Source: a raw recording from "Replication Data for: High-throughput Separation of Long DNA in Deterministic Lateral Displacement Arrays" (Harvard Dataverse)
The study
The authors pump purified, stained DNA through deterministic lateral displacement arrays, pillar arrays meant to shift larger objects sideways, and test how DNA length, concentration and flow speed affect its path. There are no cells.

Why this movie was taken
It is one of a set made at several pressures and three lambda concentrations, to test sorting of long DNA from a background of short fragments. Here phage lambda DNA (48.5 kbp, 230 µg/mL) is mixed with a 0.25-10 kbp ladder (100 µg/mL) at 200 mbar, about 1600 µm/s in the gaps. Sample enters the array along one side, next to DNA-free buffer; this is the outlet region. Left panel: lambda (YOYO-1); right: ladder (YOYO-3), same region and time; sides and dyes are inferred. Pillars are unstained (pitch about 18 µm, gaps 2.8 µm). Flow is right to left (inferred). 10x widefield, 1.6 µm/pixel, 220 raw frames 51.7 ms apart, from 24.27 to 35.60 s of a 60 s recording. Flow start is unknown. Moving DNA is motion-blurred and apparent motion can be aliased; panels are not registered, bleed-through is uncorrected and brightness is not comparable between panels.

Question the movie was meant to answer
Where across the array's width does each DNA sample leave, how do the two distributions compare, and are they steady over time?

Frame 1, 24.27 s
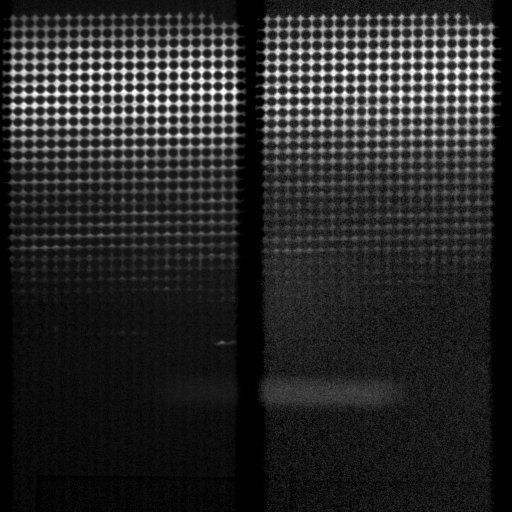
The system is stained, cell-free DNA pumped through a forest of pillars. Phage lambda DNA is a long, flexible coil, while the ladder fragments are shorter and more compact. In deterministic lateral displacement, small objects follow the fluid's zigzag streamlines, and objects above a critical size are bumped sideways at successive pillars. DNA complicates this rule because strong shear can stretch a coil. At 230 µg/mL, lambda is also probably about twice the concentration at which its coils overlap (from a ratio of about 4 at 400 µg/mL in other work [PMC10893274]), so the molecules may entangle and move collectively. The movie tests whether lambda still leaves the array apart from the ladder.

At this moment both populations fill the spaces between pillars along the same side of the array, and they overlap broadly. Lambda is most abundant about eight rows in from that edge and scarce in the first rows, where the ladder is less depleted. It then thins, with a faint second band farther across, and fades out by about row 27 of some 30. The ladder's faint line near lambda's second band could be bleed-through. One short bright strand lies in the last row, against the opposite sidewall, perhaps a lambda bundle bumped all the way across. The diffuse ladder-channel patch lacks pillar pattern, so it is probably stray light. Separation is incomplete at best, and one frame cannot establish steadiness.

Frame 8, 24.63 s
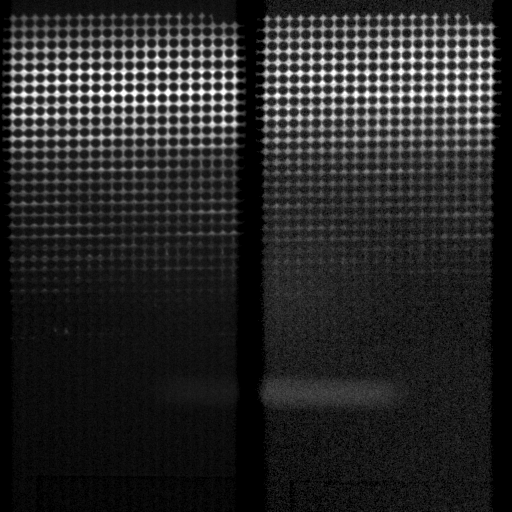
Both DNA populations keep flowing through the same lanes, while the inner edge of the stream fluctuates. Lambda remains most abundant in the same rows, but more of it now fills the rows just beyond that core, especially upstream, so the drop to the dim zone is sharper there. The ladder brightens in corresponding rows, which suggests shared transport, although bleed-through could contribute. Farther across, lambda's continuous outer line has faded and its strongest outer line now lies about one row nearer the sample side, so the second band is not fixed.

The bright strand was moving: it swept downstream along the opposite sidewall at more than 1 mm/s, stretched over many gaps. It moved inward by one row only where the wall itself steps inward, so this was the lane's geometry and not migration toward the main stream. Most of it then left, but bright remnants have just come to rest in two gaps of that wall row, so lambda may catch briefly there. It was probably a stretched bundle or cluster. Uneven supply or elastic disturbances in crowded, entangled lambda could explain the shifting edges, but 0.36 s cannot distinguish them. Separation remains poor.

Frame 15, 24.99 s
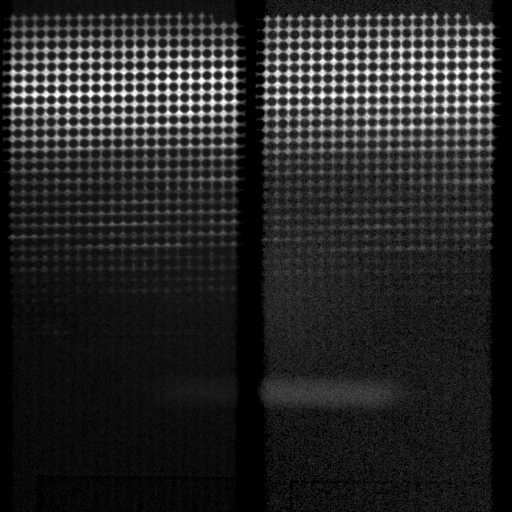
Lambda is arriving as uneven, thread-like parcels that the flow carries toward the outlet. In the outer fringe, a concentrated segment of lambda along one row passed downstream over about 0.25 s, its trailing end moving at roughly 1 mm/s, plausible beside the 1600 µm/s gap speed. As it left, a new segment entered upstream about one row farther from the sample side. The outermost strong line has therefore shifted outward, reversing the earlier inward shift; the fringe appears to wander rather than migrate steadily.

The same passage explains the core: the lambda-rich edge seen mainly upstream before now extends across the region, so the drop into the dim zone is sharper downstream too. The ladder shows fainter changes in corresponding rows, consistent with shared transport or bleed-through.

These moving inhomogeneities favour fluctuations generated upstream, either in the supply or by entangled lambda deforming within the array, over trapping in this part of the fringe. The opposite wall row behaves differently: a remnant of the earlier strand was seen repeatedly in one gap through this interval, probably lambda held at a pillar. The broad overlap persists, so the ladder remains poorly separated.

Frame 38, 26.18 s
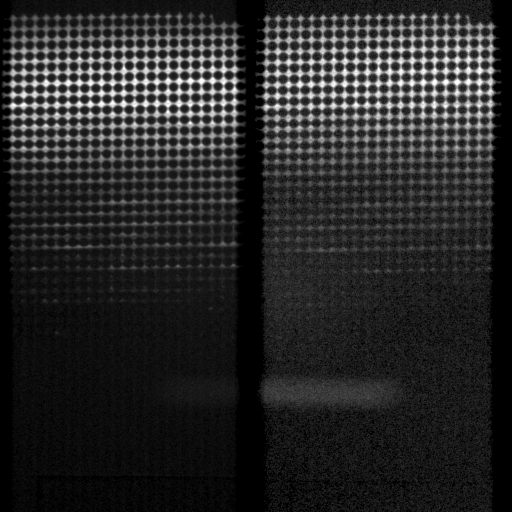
Lambda keeps arriving in fluctuating parcels, and its distribution has broadened at the inner edge. The abrupt drop beyond the core has softened as more lambda fills the next few rows, reversing the earlier sharpening. In the outer fringe, short concentrated segments have come and gone, and a nearly continuous line now runs about two rows beyond the previous outermost strong line.

Concentration patterns cross the main fringe at about 0.9 mm/s but travel through the dense core at only about 0.55 mm/s, probably because crowded lambda raises the local viscosity. Since the last note the fringe has been replaced about three times and the core nearly twice. The core nevertheless stays in the same rows: its average path looks stable, while its edge depends on what arrives from upstream. Entangled lambda stretching into strands is one plausible source; uneven supply remains possible.

The ladder shows a similarly softer edge and matching outer lines, through co-transport or bleed-through. Separation is still poor. Along the opposite wall, the held lambda came free and crept downstream gap by gap, at roughly 0.2 mm/s. A later body ran down the same lane, slowed, and has just reached the same gap, so retention there is brief and repeated.

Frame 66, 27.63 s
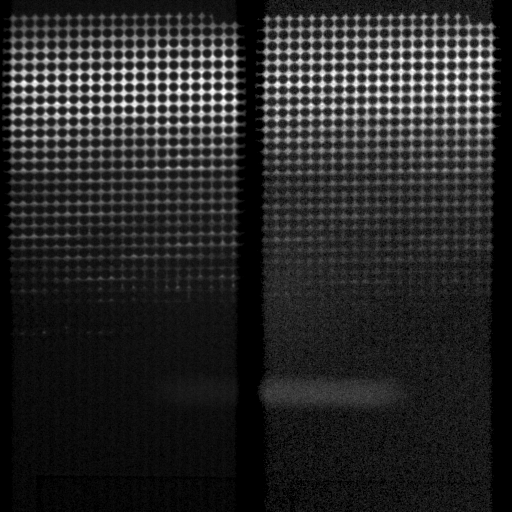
Lambda keeps renewing the same dense core while its dilute fringe reorganises. Some three to four fringe transit times have passed, yet the core occupies the same rows. In the fringe, short concentrated segments repeatedly entered upstream and were gone by later views. The outermost strong line now lies about one row farther out, and lambda is spread more evenly across the rows inside it. This supports fluctuating delivery around a stable average path, with no steady outward drift.

About three rows beyond the main fringe, in the last row against the opposite wall, intermittent lambda now marks several gaps in the downstream half. Bodies run in from upstream, slow toward the outlet and pause for about 0.2 s, often in the same gap, before moving on or fading. The lone spot was therefore lambda briefly held in a sparse wall stream, perhaps strands or clusters bumped fully across. Another compact body crept along the fringe's far edge at under 0.2 mm/s, halted at a pillar and faded, probably lambda hooking from pillar to pillar.

The ladder's outer lines have weakened and partly follow lambda's new pattern, again through bleed-through or co-transport. Its broad distribution still overlaps lambda, so separation remains poor.

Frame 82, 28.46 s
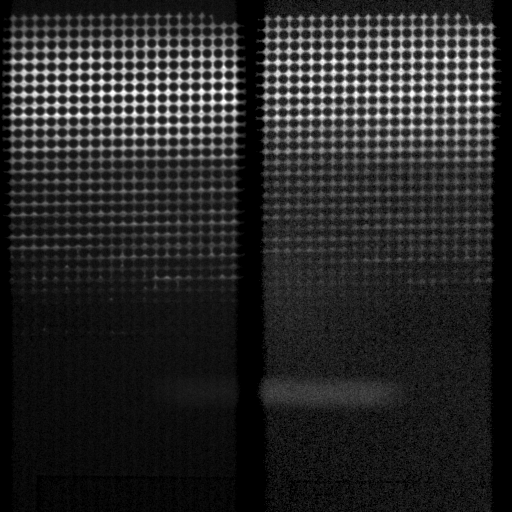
Lambda's dense core has regained a sharper inner edge, undoing the softening seen at 26.18 s. Concentrated lambda first entered upstream in the rows just inside that edge, then filled them downstream, while the bright line just beyond weakened. The core itself held its rows, so supply or upstream deformation still appears to vary around a stable average path.

In the fringe, a fresh segment entered upstream late in the interval; its front advanced about five gaps in 0.15 s (roughly 0.6 mm/s), staying in its row. Short branches at its front reach across to the next row, probably lambda strands draped around pillars and straddling lanes, which may slow it. A compact body about two rows farther out crept downstream at only about 0.2 mm/s, several times slower than its neighbours, also consistent with lambda catching on successive pillars. The sparse wall row has faded to a few spots, one of them seen in a single gap over about 0.2 s, which supports passage with brief retention.

The ladder's edge sharpened too, with matching outer lines. Co-transport or bleed-through remains unresolved, and the two populations still overlap broadly.

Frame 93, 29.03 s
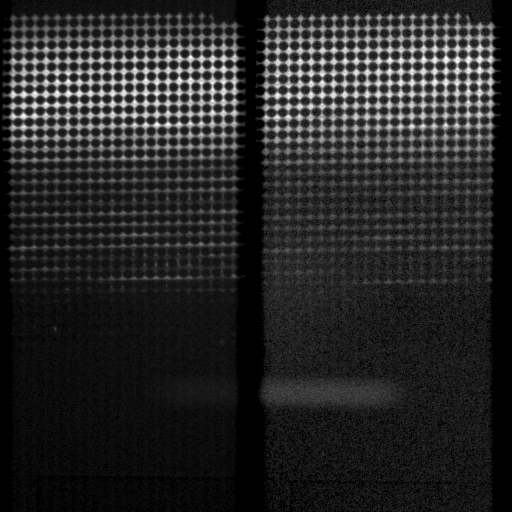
Lambda is being delivered to the fringe in short bursts, each swept out quickly along its row. The branched segment that entered last time crossed downstream and left within about 0.3 s, advancing five to seven gaps per 0.1 s. That is roughly 1 mm/s, faster than the 0.6 mm/s of its front on entry, as if strands draped across lanes had let go. A second segment passed about two rows nearer the core at similar speed, and a third then refilled the outermost row from upstream. Because successive segments reuse nearly the same rows, the array probably sets the paths while upstream supply or entanglement sets the timing.

The core stays put. The dense rows seen upstream last time have filled downstream, widening the core by under a row there, while lambda just beyond has thinned, so its edge is now sharp across the whole region. Short links between rows in the upstream fringe may be strands draped around pillars.

The wall row has dimmed to one spot: a body that slowed as it ran downstream and then stayed in one gap for about 0.2 s, which is brief retention rather than successive arrivals. The ladder's edge follows lambda's, so separation remains poor.

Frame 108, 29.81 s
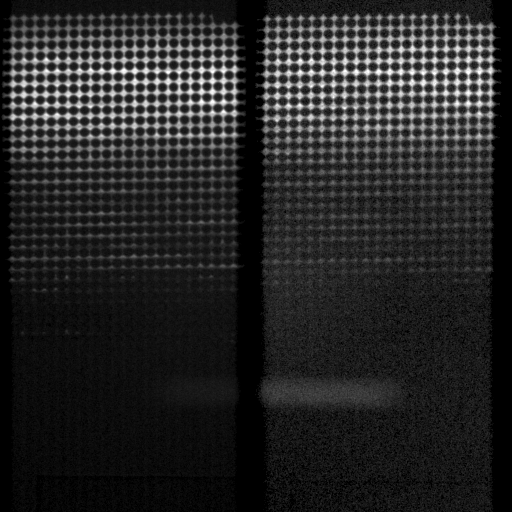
Lambda's dense core has begun to lose its sharp inner edge, the second such softening after the one at 26.18 s. Extra lambda first appeared upstream in the rows just beyond the edge, then filled them downstream, so the core now grades into the fringe. Nearly two fringe transit times have passed and the core still holds its rows, so the edge probably fluctuates repeatedly with what arrives from upstream rather than drifting.

In the fringe, the concentrated segment in the outermost row was swept out within about 0.4 s, and lambda entering one row nearer the sample replaced it as the outermost strong line. Only short fragments remain beyond it, probably strands or small clusters.

The wall row again carries spots in several gaps. They appear intermittently, some pausing in one gap for about 0.15 s, so lambda both passes along this row and is briefly held in it. The ladder's edge and outer lines shifted likewise, through co-transport or bleed-through, and separation remains poor.

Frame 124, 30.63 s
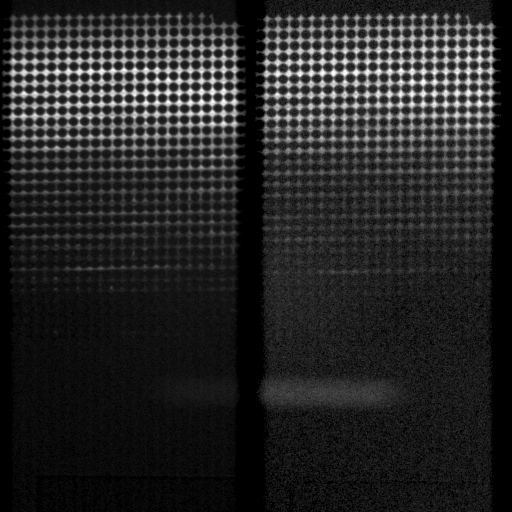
Lambda has kept one outer-fringe path for about two transit times while successive parcels run along it. The outermost strong row stays put, but its concentrated segment keeps changing position. One that entered upstream crossed and reached the downstream end about 0.25 s later, roughly 1 mm/s if I matched it correctly, and another now occupies the middle. This strengthens the view that the array sets the path and upstream delivery sets the timing.

Just inside that row, a short segment passed about two rows nearer the core, and the intervening rows have since thinned, so the outer band stands apart more clearly. Faint links between these rows may be strands draped around pillars.

The core holds its rows, while its edge remains graded, with slightly more lambda entering the rows beyond it upstream. The far row brightened briefly, then faded to about one spot, again suggesting intermittent passage. The ladder's outer line shows a matching segment, through bleed-through or co-transport, and separation remains poor.

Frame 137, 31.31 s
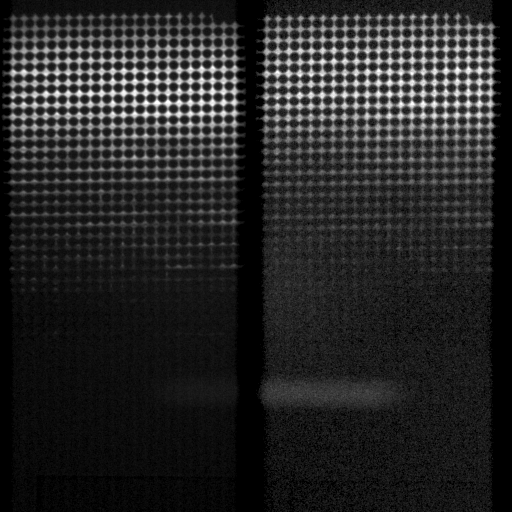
Lambda keeps travelling through the fringe as separate parcels, and this interval shows that lanes run at different paces. A faint segment about two rows beyond the fringe's edge crossed some 12 gaps in 0.36 s while staying in its row, about 0.6 mm/s. Parcels in the outer fringe, including the new one entering the outermost strong row, ran at about 0.7 mm/s, while the inner fringe kept to about 0.9 mm/s and the dense core to about 0.55 mm/s. Transit therefore takes about 0.4 s in the inner fringe but nearer 0.65 s in the core. These paces are compatible with 1600 µm/s in the gaps, since flow slows where spaces widen. Crowded lambda probably slows the core, whereas strands catching on pillars could slow the sparse outer parcels.

The outermost row emptied as its segment left, then refilled upstream in nearly the same place, again suggesting array-set paths and intermittent supply. Extra lambda also entered upstream just beyond the core and spread downstream, making this the most gradual edge so far, while the core held its rows.

The ladder follows these changes weakly, through co-transport or bleed-through, and still overlaps lambda broadly.

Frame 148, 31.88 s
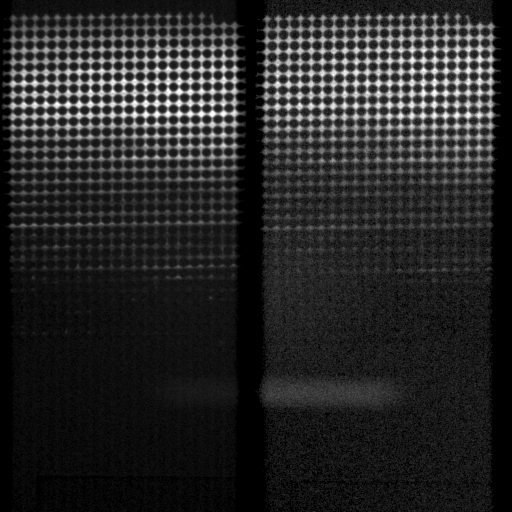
Lambda has pushed its dense core outward. Concentrated DNA entered upstream in the rows bordering the core and spread downstream, so the core now reaches about two rows farther across there and drops more sharply into the fringe. The brightest rows upstream have moved out by only about one row, so this again looks like fluctuating delivery rather than steady drift.

In the outermost strong row, two short lambda segments crossed one after the other without leaving it, each moving four to five gaps per 0.1 s. That is about 0.8 mm/s, slightly faster than outer-fringe parcels last time. Lambda then refilled the row behind them, while a new segment entered one row farther out.

Nearer the core, an advancing front has joined one row into an almost continuous line, and the rows between these two paths stay dilute. Sparse spots farther across changed position, again favouring intermittent passage of strands or clusters.

The ladder's edge and outer lines changed in matching rows, through co-transport or bleed-through, and separation remains poor.

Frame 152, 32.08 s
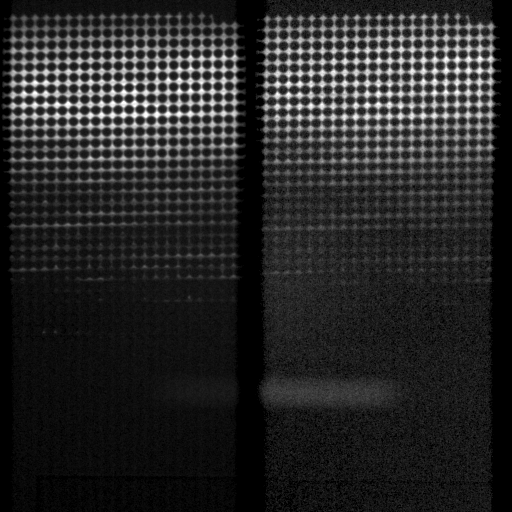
Lambda's outward bulge at the core is already being carried off, which shows it was a dense parcel passing through, not a lasting shift. Its concentrated edge has moved from the upstream half into the downstream half, while the same rows upstream have begun to thin. The core itself holds its rows.

In the fringe, the outermost strong row is losing its supply. Its concentrated lambda has moved downstream, and new lambda has entered upstream one row to either side. A short segment just beyond it kept to its row for seven to eight gaps in 0.2 s, about 0.7 mm/s, within the earlier range. Lambda can therefore switch lanes between parcels without a parcel visibly changing lanes here, so the switch probably occurs upstream, through uneven supply or entangled DNA rearranging.

Another faint segment has entered about two rows farther out. The ladder's outer lines split in matching rows, through co-transport or bleed-through, and separation remains poor.

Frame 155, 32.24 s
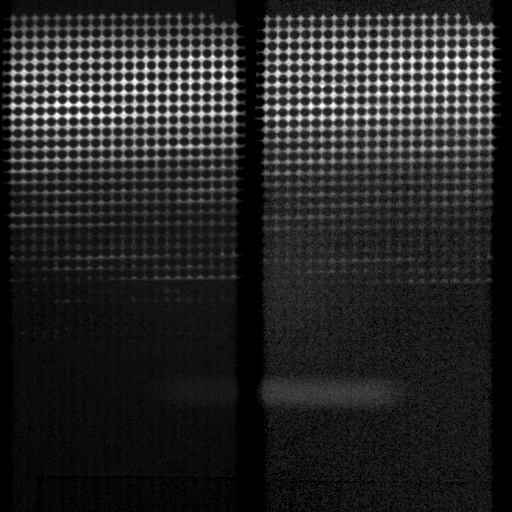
Lambda's lane switch is now nearly complete. The old outermost strong row has emptied downstream, leaving a short segment, while lambda enters upstream one row farther out. A short parcel ahead of it in that new row crossed five to six gaps per 0.1 s without leaving the row, about 0.9 mm/s, and has almost gone. This supports a switch made upstream.

The core also carries parcels: its densest patch moved about six gaps downstream, roughly 0.7 mm/s if I matched it correctly. Its outward bulge now lies near the downstream end as the rows behind it thin, and the two lines nearer the core fade upstream.

In the faint segment farther out, one spot with a streak across rows stayed at the same gap for about 0.1 s while the front advanced, then vanished. Lambda probably hooked briefly on a pillar there, though successive arrivals could mimic this.

The ladder's outer lines shifted likewise, through co-transport or bleed-through, and separation remains poor.

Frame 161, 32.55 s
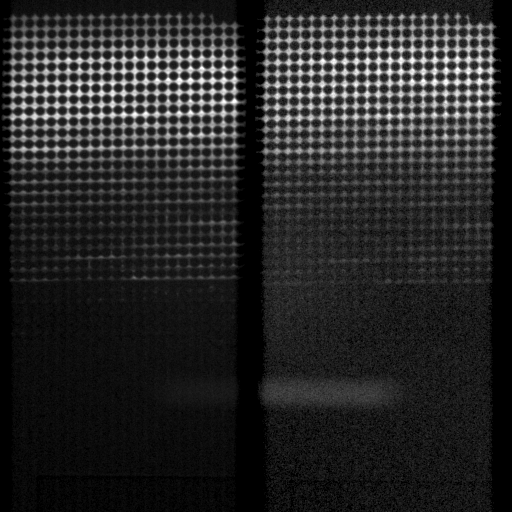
Lambda's core bulge is being washed out from its outer side, supporting the view that it was a passing dense parcel. The outermost row of the bulge has thinned in both halves, so the drop now lies about one row closer to the sample side. The next row in still carries a second dense segment, which has moved into the downstream half as the upstream end thins. The core keeps its average place.

In the fringe, the lane switch is complete: lambda now runs along most of the new outermost row, with a denser parcel following in it. Two rows nearer the core, a short segment entered upstream and its front crossed about ten gaps in 0.2 s without leaving its row, roughly 0.9 mm/s, within the earlier range. Behind it, fresh lambda is refilling several previously dilute rows upstream at once, suggesting a change in supply or entangled DNA broad enough to span neighbouring lanes.

The sparse segments farther across are nearly gone, so any hooking on pillars was brief. The ladder's edge and lines follow lambda's, through co-transport or bleed-through, and separation remains poor.

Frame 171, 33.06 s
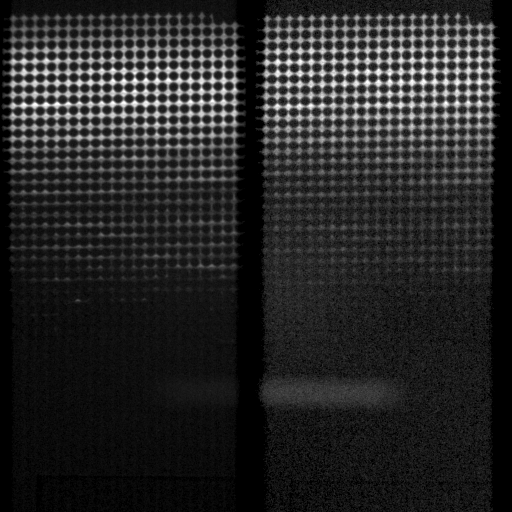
Lambda's outer lane has switched back toward the sample. The dense parcel in the outermost row ran out along it at about 0.9 mm/s, leaving only weak lambda behind. The strongest outer supply now enters upstream one row nearer the core, reusing a nearby path.

About two rows beyond that old lane, a bright compact body, probably a lambda bundle or cluster, crossed roughly nine gaps in 0.25 s, about 0.7 mm/s, without leaving its row. It first appeared as a streak reaching across rows, then as a compact spot, so it may have released from a pillar or relaxed as it moved. Its steady advance argues against lasting trapping.

In the core, the last dense segment of the bulge has run out downstream, about 1.2 s after the bulge was first noted. Another dense patch entered upstream and passed through one row while the rows just inside the edge dimmed. Lambda meanwhile strengthened a few rows farther out, especially upstream, so the edge is graded again around a stable core. The ladder's edge softened and its outer lines faded in parallel, through co-transport or bleed-through, and separation remains poor.

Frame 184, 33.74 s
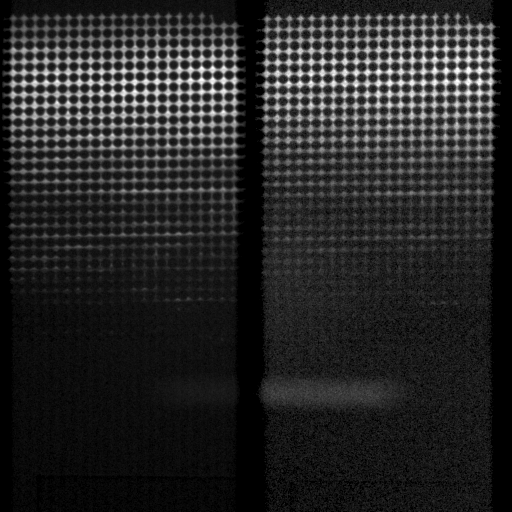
Lambda's fringe has rearranged again, with its most concentrated lanes now closer to the sample side. The short segment in the outer row ran downstream, and no equally strong parcel replaced it. Lambda instead entered upstream along two inner paths. One path, just beyond the core's graded edge, has filled from upstream into the clearest line, and the other lies about three rows inside the old outermost strong row. An earlier parcel near the core's edge advanced five to six gaps per 0.1 s in its row, about 0.9 mm/s, again consistent with array-set paths and uneven upstream delivery.

Farther out, a fresh sparse lambda segment has just entered, so the fringe's reach has not shrunk. Streaks across rows in the upstream fringe are probably strands draped around pillars.

The core holds its rows while dense patches pass through it. The ladder brightens along the same inner line and weakly in part of the sparse segment, where little ladder is otherwise seen. That favours bleed-through or ladder carried with a lambda bundle. Separation remains poor.

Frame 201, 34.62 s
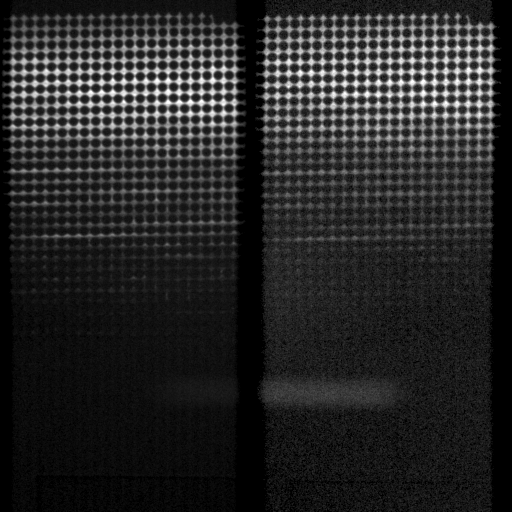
Lambda is again arriving in pulses, both in the core and in the fringe. In the core, dense lambda has entered upstream two to three rows farther out than the previous densest patch. The core's outer rows are therefore denser and fall away more sharply upstream, probably another passing dense parcel, but the rows beyond have not filled, so the edge itself has not moved outward.

In the fringe, a concentrated segment entered the outer strong row as an earlier segment one row nearer the sample ran out. Its front crossed eight to nine gaps per 0.15 s, about 1 mm/s, near the usual fringe pace. It kept to the row that carried the outer line last time, while lambda refills the neighbouring inner row. This fits array-set paths and uneven upstream delivery.

The line just beyond the core has weakened, and another parcel ran about two rows nearer the sample. The sparse far segment washed out, leaving only spots and faint lines. The ladder's edge and outer line follow lambda's, through co-transport or bleed-through, and separation remains poor.

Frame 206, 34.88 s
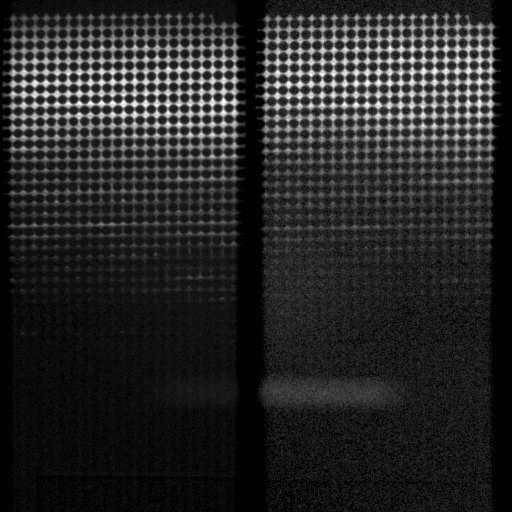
Lambda continues to arrive as parcels that hold their rows, and the far fringe shows this clearly. One small cluster there ran downstream about six gaps in 0.15 s (roughly 0.7 mm/s). A stronger segment then entered upstream in the same row and advanced about five gaps in 0.1 s, with a fainter one about two rows farther out. Reuse of that sparse row suggests the array sets paths even for these strands or clusters, while their timing comes from upstream.

In the main fringe, the outer segment has largely run out, and the strongest line is again one row nearer the sample. The core's dense patch moved from the upstream half into the downstream half, confirming that it was passing through. Lambda has meanwhile strengthened upstream at the core's edge and in a row just beyond it.

The ladder channel shows a faint match to the new far segment where ladder is otherwise scarce, favouring bleed-through or ladder carried with lambda. Separation remains poor.

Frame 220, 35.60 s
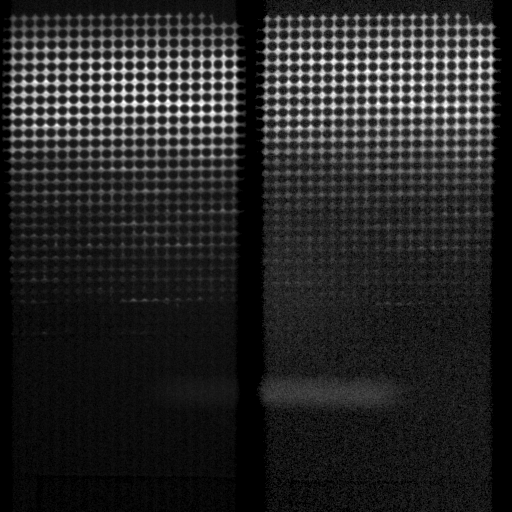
Lambda ends the movie as it has behaved throughout, with a stable dense core and an outer fringe rebuilt by each arriving parcel. One concentrated patch in the core's outer part kept to its row for about 14 gaps in 0.36 s, roughly 0.7 mm/s. Denser lambda entered behind it upstream and broadened the brightest rows.

The strongest fringe lines were swept out, one segment moving at about 1 mm/s, and short new segments now enter several rows instead. Far beyond them, a bright strand or cluster follows the row of the earlier faint segment. A small streak beside it ran in from upstream and then stayed at one gap for about 0.15 s. Earlier bodies halted at that same gap, so lambda probably hooks there on a particular pillar.

The ladder weakly matches even this far segment, through bleed-through or co-transport. Over 11 s, both populations leave mainly along the sample side and overlap broadly, although the ladder is relatively richest in the first rows, where lambda is scarce. Lambda's average path is steady but its fringe is not, probably because entanglement or uneven supply upstream makes delivery irregular.

